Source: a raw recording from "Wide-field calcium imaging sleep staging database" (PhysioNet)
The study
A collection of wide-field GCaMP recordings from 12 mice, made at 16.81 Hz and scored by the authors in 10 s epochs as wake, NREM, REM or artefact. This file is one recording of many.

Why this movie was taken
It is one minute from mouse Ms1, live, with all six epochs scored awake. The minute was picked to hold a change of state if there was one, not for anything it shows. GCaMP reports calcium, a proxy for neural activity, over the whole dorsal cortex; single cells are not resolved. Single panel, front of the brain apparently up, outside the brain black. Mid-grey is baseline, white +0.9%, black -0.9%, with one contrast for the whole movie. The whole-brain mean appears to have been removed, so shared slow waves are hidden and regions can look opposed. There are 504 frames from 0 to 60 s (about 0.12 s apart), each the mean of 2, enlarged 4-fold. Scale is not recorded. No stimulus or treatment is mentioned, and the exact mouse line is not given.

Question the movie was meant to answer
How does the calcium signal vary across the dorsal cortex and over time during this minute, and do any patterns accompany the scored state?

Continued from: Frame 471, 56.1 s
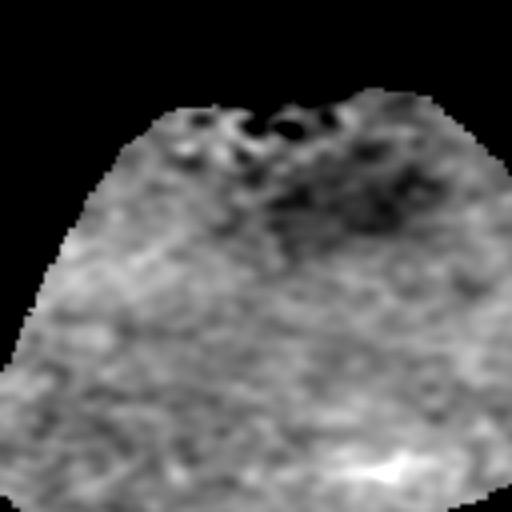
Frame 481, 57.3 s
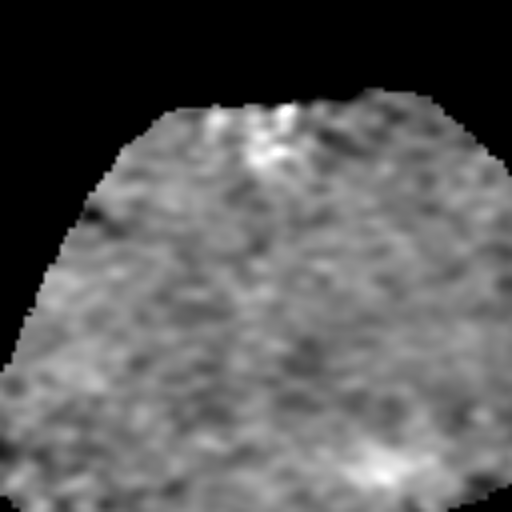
Frontal-motor cortex comes out of its one-sided trough within about a second, probably as motor neurons resume firing. The low stays near 0.45% through 56.4 s, is shallower by 56.7 s, is about half as deep at 56.9–57.0 s, when a weaker band reaches both hemispheres, and is gone by 57.3 s. Its midline edge softens and crosses slightly into the other hemisphere at 56.3–56.4 s, so the sharp edge at 56.1 s was not a fixed vessel boundary, and reduced firing becomes somewhat more likely. The raised sensorimotor cortex opposite fades before the trough does, so mean removal does not tightly link them.

The front midline turns from low spots to a beaded high by 56.7 s. A similar flare accompanied the end of the low at 17.8 s, so medial motor firing may contribute, though the beads still suggest the sagittal sinus.

The compact rear high stays strong through 57.0 s while the trough fades, then weakens, which favours slower blood or position settling there. No broad wave crosses central cortex.

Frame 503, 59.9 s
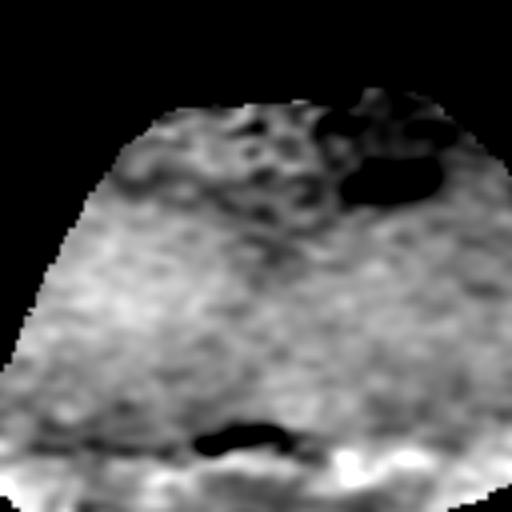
The awake brain probably undergoes another movement-related jolt at the end of the minute, with somatosensory activity that starts slightly before it. Lateral cortex, probably somatosensory, begins to rise softly on both sides at about 59.3 s, before the frontal low appears. By 59.9 s it reaches about 0.45% in the hemisphere of the stronger 48.9 s rise and 0.25% in the other. Limb or body input could drive that firing. Mean removal would raise these areas as the margins darken, but does not easily explain the earlier start, and the movie ends before any decay shows.

From 59.5 s, frontal cortex on the side of the 56.1 s trough drops to about 0.6–0.8% below baseline with sharp edges. The posterior border turns strongly high on both sides behind a dark midline strip. This repeats the 5.0, 34.5 and 49.1 s pattern and favours brain shift against surface vessels over motor neurons falling silent.

Earlier, the previously low frontal-motor cortex rises by about 0.2% at 57.5–58.2 s, eases by 58.8 s and rises again at 58.9–59.4 s, perhaps rebounds in firing, before the jolt cuts it off. The rear high narrows gradually, as settling blood or position might. Varied local patterns thus accompany unchanged wake scoring.

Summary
The awake dorsal cortex works as linked frontal-motor, somatosensory, retrosplenial and visual areas. Firing brings calcium into their neurons, and GCaMP reports the pooled, mean-removed result. Frontal-motor cortex varied most. It dipped repeatedly for about 0.5–2 s (2.1, 5.0, 7.4, 9.2, 17.2 and 56.1 s), sometimes on both sides and sometimes on one. It rose on both sides at about 26.9, 30.8, 36.2 and 51.2 s, with paired central lows clearest at 36.2 and 51.2 s. Lateral cortex, probably somatosensory, rose against a low posterior midline near 14.6 s. Sensorimotor cortex rose in one hemisphere at 32.8 s and the other at 37.9 s, then on both sides at 48.9 s. Between events, as at 18.8 s, the cortex showed only fine mottle.

Abrupt, sharp-edged changes at the front and rear margins near 5.0, 10.4, 34.5, 48.8 and 59.5–60.0 s probably reflect brain movement against vessels. Slower rear fading, still present at 50.3 s, suggests blood or position settling. Falling firing was therefore only one explanation for the frontal lows.

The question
The movie answers this partly. Calcium varies by region and over fractions of a second to seconds: near-uniform at 18.8 s, midline against lateral at 14.6 s, one-sided at 32.8 and 37.9 s, and paired somatosensory at 48.9 s. The strongest signals, at the margins at 0.0, 10.5 and 59.9 s, are the least securely neural.

Varied local patterns occurred while every epoch was scored awake, and no large travelling wave was seen. This minute holds no NREM or REM, but another recording of the same mouse, mostly in REM, shows the frontal wedge and one-sided frontal lows too, so neither is specific to waking. Sudden two-sided rear highs occur four times here and more often in a second awake recording, but barely at all in the REM one, which supports movement as their cause. Mean removal would hide shared slow waves, and behaviour is not shown.

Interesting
1. *Somatosensory activity with jolts.* Lateral cortex rose on both sides with margin disturbances at 48.8 and 59.5 s, and nearly the same map appears during a jolt in another awake recording of this mouse. At 48.8 s the rises came and went with the jolt; at 59.3 s they began slightly before it. Sensory firing during movement is plausible (moderate confidence), and facial movements do raise somatosensory and motor calcium in awake mice (PMC9653484), but a repeatable artefact is not excluded. Body video, motion registration and a calcium-insensitive reference signal would test this.

2. *Frontal wedge after jolts.* Two-sided frontal rises with central lows followed jolts at 34.5 and 48.8 s by about 1.5–2.5 s. Motor firing after movement, or blood drawn into somatosensory cortex, could explain this (low confidence: the 26.9 s rise had no clear jolt before it). Haemodynamic correction would separate these.

3. *One-sided sensorimotor changes.* Soft rises in opposite hemispheres at 32.8 and 37.9 s could accompany movements of opposite limbs (low to moderate confidence, one event each). Lows at 10.4 and 56.1 s occupy much the same territory as the 32.8 s rise, so one motor area may fire more and less, although sharp edges at 10.4 and 59.9 s point to vessels or window anatomy. Limb tracking, vessel maps and electrodes in both motor cortices, with analysis repeated without mean removal, would decide.

